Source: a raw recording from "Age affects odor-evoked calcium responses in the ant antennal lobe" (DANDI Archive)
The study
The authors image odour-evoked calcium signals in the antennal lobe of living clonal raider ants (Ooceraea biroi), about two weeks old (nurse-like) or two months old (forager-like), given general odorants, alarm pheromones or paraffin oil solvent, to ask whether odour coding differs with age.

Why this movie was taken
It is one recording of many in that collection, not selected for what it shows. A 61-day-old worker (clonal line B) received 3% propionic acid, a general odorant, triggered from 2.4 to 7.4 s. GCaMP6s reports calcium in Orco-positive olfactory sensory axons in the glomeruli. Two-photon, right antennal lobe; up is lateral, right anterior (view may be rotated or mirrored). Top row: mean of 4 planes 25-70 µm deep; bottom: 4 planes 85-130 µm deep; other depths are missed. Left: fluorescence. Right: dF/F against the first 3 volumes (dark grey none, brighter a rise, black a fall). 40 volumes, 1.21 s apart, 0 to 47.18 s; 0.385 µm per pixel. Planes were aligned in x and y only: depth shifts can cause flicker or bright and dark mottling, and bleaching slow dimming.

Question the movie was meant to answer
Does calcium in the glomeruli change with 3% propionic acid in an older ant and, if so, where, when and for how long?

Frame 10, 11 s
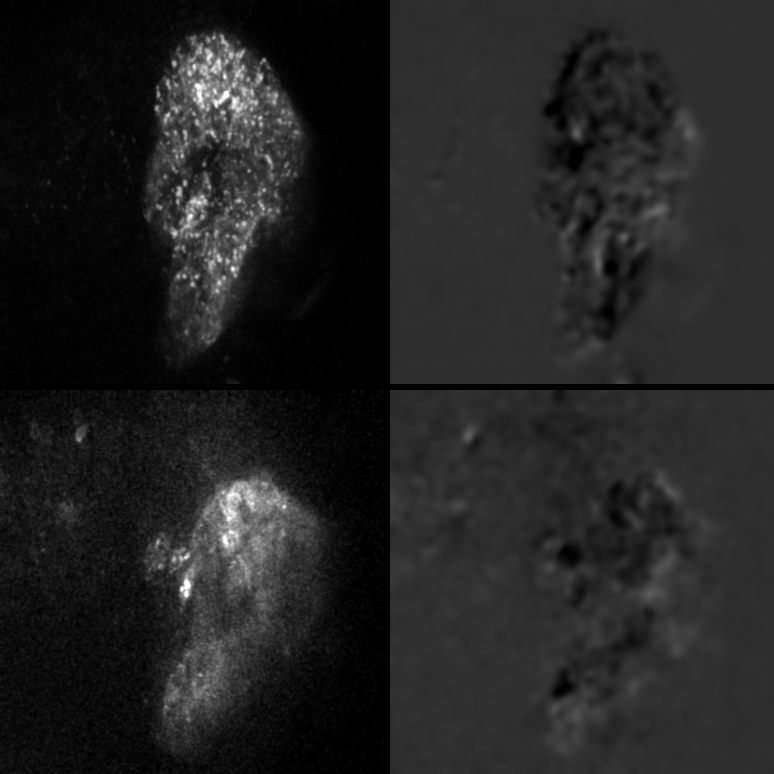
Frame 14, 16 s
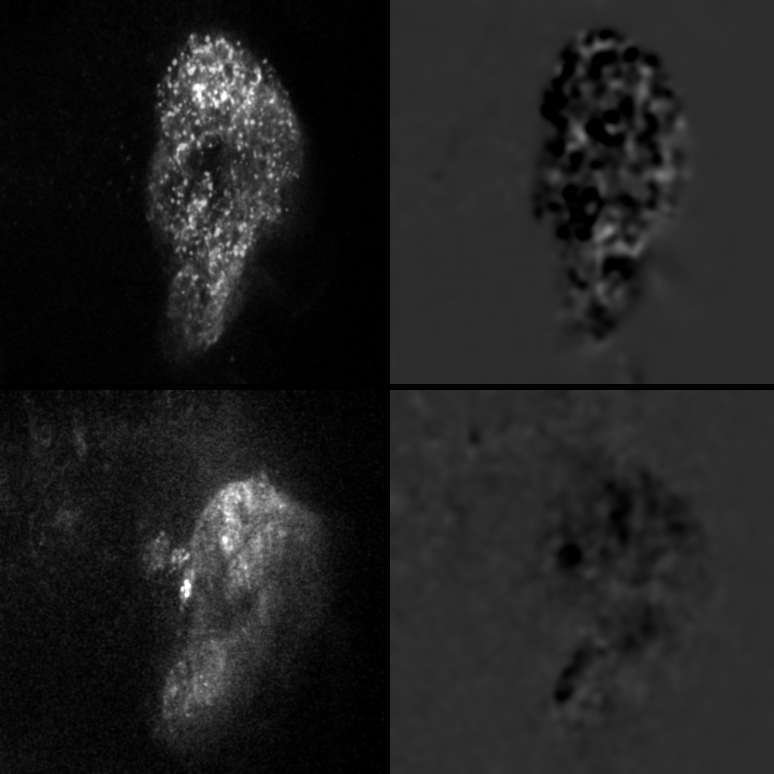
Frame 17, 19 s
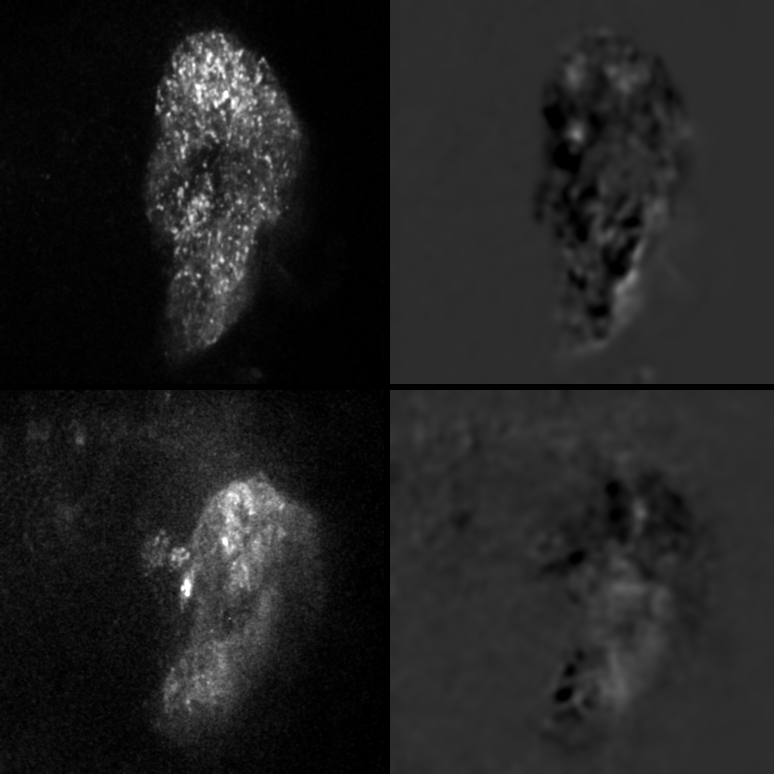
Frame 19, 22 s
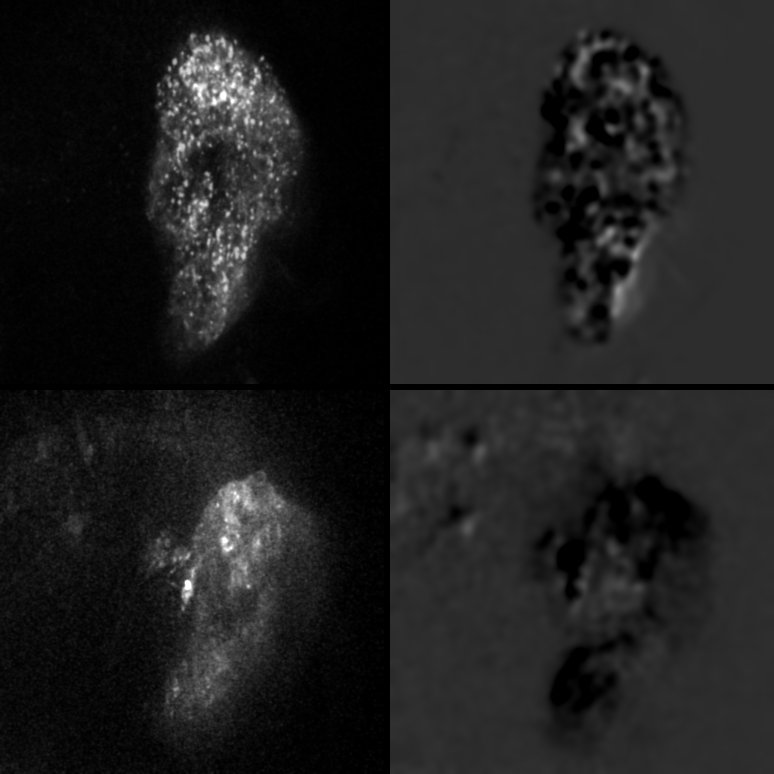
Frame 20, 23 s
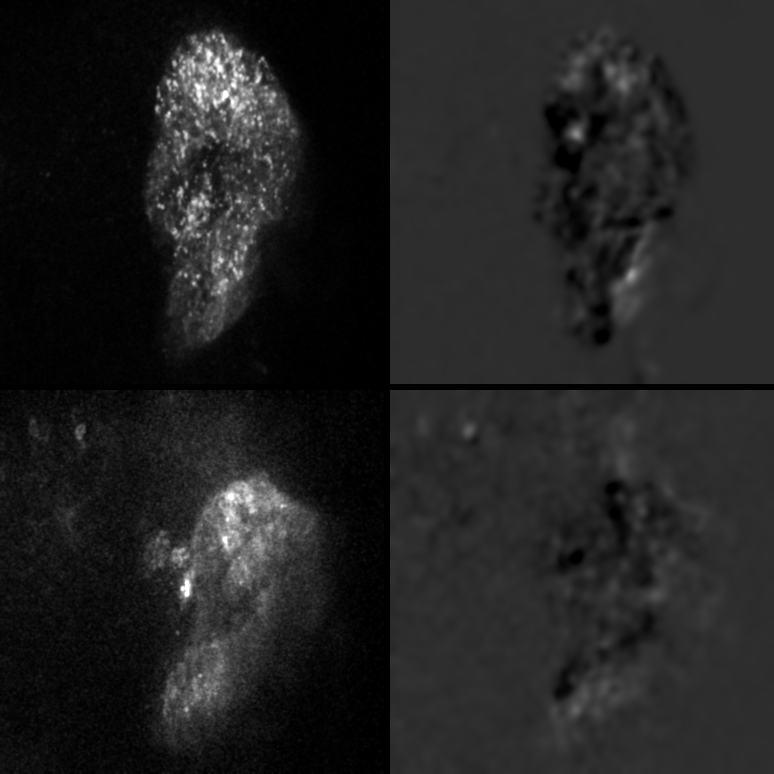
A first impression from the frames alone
Compact calcium-like rises begin after the odour valve closes and show little decline by the end of the recording. Seen in frames: none of the four patches is clear during the pulse. They appear afterwards, return to the same places after each jolt, and are still about 23 to 49% above baseline at 47 s. The lateral patches stay brighter at later jolts than at the first, when they fell below baseline. Established: direct odour-evoked calcium in sensory axons usually starts within a second or so of odour arrival and falls after it ends. Inference: a late, persistent rise in a few sets of Orco-positive axons could come from lingering vapour or ligand trapped in sensilla, slow modulation of terminals, an off- or after-response, or spontaneous activity. The notes record that a steadier propionic acid recording of this ant rises at the same four places and its ethylpyrazine recording does not, which argues against chance displacement. Without a solvent trial, the odour is not shown to be the cause.

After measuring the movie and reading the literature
Ant's smell centres light up after acid puff ends
In three old ants given a five-second puff of propionic acid, 8 of 9 smell-map spots I timed brightened mainly after the puff and stayed bright to the end of the recording; the cause is untested, but slow arrival and clearing of this sticky acid is the likeliest.

Olfactory sensory axons usually report an odour quickly: calcium climbs while the odour is present and falls afterwards (established knowledge). In this old ant given 3% propionic acid, the lateral lobe does little during the pulse; then compact patches brighten one after another and stay bright.

First, what is missing: there is no solvent trial, vapour trace, calcium-independent channel or 3D registration. The link to propionic acid rests on 4 of 4 movies of that odour (three ants) against 0 of 2 of others, only one of them in this ant.

The first reader was mostly right: three of the four areas stand. Four lateral or anterior patches sit near or below baseline in the pulse and in frames 9-14, then reach +0.29 to +0.48, at half-height by 18.6 to 24.7 s; an inner spot comes first, at 11.4 s. The posterior flank patch is edge movement.

This movie jolts in depth, so repetition is the key test. In the same ant's second propionic acid movie all five sites rise again, in the same fitted order, at 13.5 to 27.1 s. The lateral maps correlate at 0.71, above all 246 displaced comparisons; ethylpyrazine gives 0.25. Two other ants show well-bounded spots reaching half-height at 17 to 18 s and ending at +0.5 and +1.3. A 4-methyl-3-heptanone movie rises in the pulse and decays, but that ant is young and the dose is 48%.

Some results cut the other way. The correlation is 0.68 or 0.57 with other baselines and smoothing. Pixel timing agrees only at 0.42, and region medians do not reproduce the full order. Texture within patches changes, as depth shift would do. Surroundings also rise in the repeat and ant 2. Two of six detected rises in the repeat have no counterpart in main. One of nine timed sites, deep in ant 3, switches on in the pulse, near 6 s.

The likeliest explanation is mundane: carboxylic acids stick to surfaces, and in a Teflon olfactometer their output climbed through a 60 s pulse and some was recovered afterwards (PMC3715246). A slow ramp crossing receptor thresholds would recruit glomeruli in order, the most sensitive first. This is inference; slow sensory kinetics remain possible.

The source paper reports propionic acid responses, but no passage read describes a late, lasting course; figures were not visible. Its peak measure averages frames 9-14, when the four clear patches are at or below baseline here, so it could undercount; I did not rerun it. A vapour trace at the antenna and this ant's paraffin oil trials would decide it.

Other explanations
1. Depth drift or mottling. For: strong jolts in this movie; each panel averages 4 planes 15 µm apart, so tissue can move into or out of the sampled planes; texture in patches changes; dark neighbours flank the inner spot. Against: same sites in a steadier repeat, none in ethylpyrazine, large rises without large falls, well-bounded spots in other ants. It explains the posterior flank patch. For the lateral patches: about 0.15.

2. Slow intrinsic kinetics (transduction, ligand held by binding proteins, modulation of terminals) with a normal pulse. For: half-rises differ by over 10 s within a recording. Against: nothing direct; a threshold on a slow ramp predicts the same order. About 0.15.

3. Off-response or rebound after inhibition. For: weak negative values in the pulse at the anterior patch (-0.11) and in ant 2 (-0.09); Drosophila axons give negative then off responses to propanoic acid (PMC5960692). Against: +0.09 at the anterior patch in the repeat; half-rise is about 4-20 s after valve closing and signals do not decline. About 0.07.

4. Spontaneous activity or arousal. For: no solvent trial. Against: repeated sites, 4 of 4 against 0 of 2. About 0.05.

5. Acid changing pH at the indicator. Against: patches are discrete (inference). Below 0.03.

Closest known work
Nearest for the cause: PMC3715246 (opened): carboxylic acids including propanoic acid climb slowly through an olfactometer and are partly recovered after the pulse, attributed to adsorption. Same odour; no animal, different apparatus.

Nearest for the signal: PMC5960692 (opened): Drosophila sensory-axon calcium with on, off and prolonged classes; propanoic acid gave negative then off responses in some glomeruli. Differs: most positive responses fell rapidly at offset and reached baseline within the 20 s recording; pulses checked with a photoionisation detector.

PMC11265976 (opened): source paper; same odour and tissue, no late lasting course in the text read.

PMC9925048 (opened): locust receptor neurons with delayed and offset motifs, over a much shorter course.

PMC13733831 (abstract only): spontaneous calcium events in pupal O. biroi; not adult odour trials.

PMC4735300 (listing only): prolonged tonic responses from a fly larval receptor.

PMC10334690, the group's earlier antennal lobe paper: not available, so unchecked.

Left as new: the late, lasting, site-repeating course in the ant antennal lobe with 3% propionic acid.

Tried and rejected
- Posterior flank patch: edge movement.
- Whole-lobe brightening: main shallow mean ends at about 0.96 of baseline.
- First-three-frame baseline for the repeat: the brain shifts there; later frames used.
- Pixel-level half-rise correlation: rho 0.42, neighbouring pixels not independent, p-value ignored; region medians do not reproduce the full order.
- Early deep responses in the main ant, its repeat and ant 2: none clear in frames 9-14. Deep planes of the repeat do show late rises; not analysed further.
- Patch (168,221): follows jolts.
- Sigmoid fits at ethylpyrazine patches: small negative or meaningless amplitudes.

Could averaging or excerpting produce it? In part. Only two means of 4 planes (8 of 33) are available, rebuilt from 8-bit panels, so depth motion can change a patch, and true 3D registration is impossible. The dF/F display was not used for numbers; saturation is about 0.05%. It is unlikely to give the same sites in two trials, but it is not excluded for a single patch. The clip ends at 47 s, so how long the rises last is unknown.

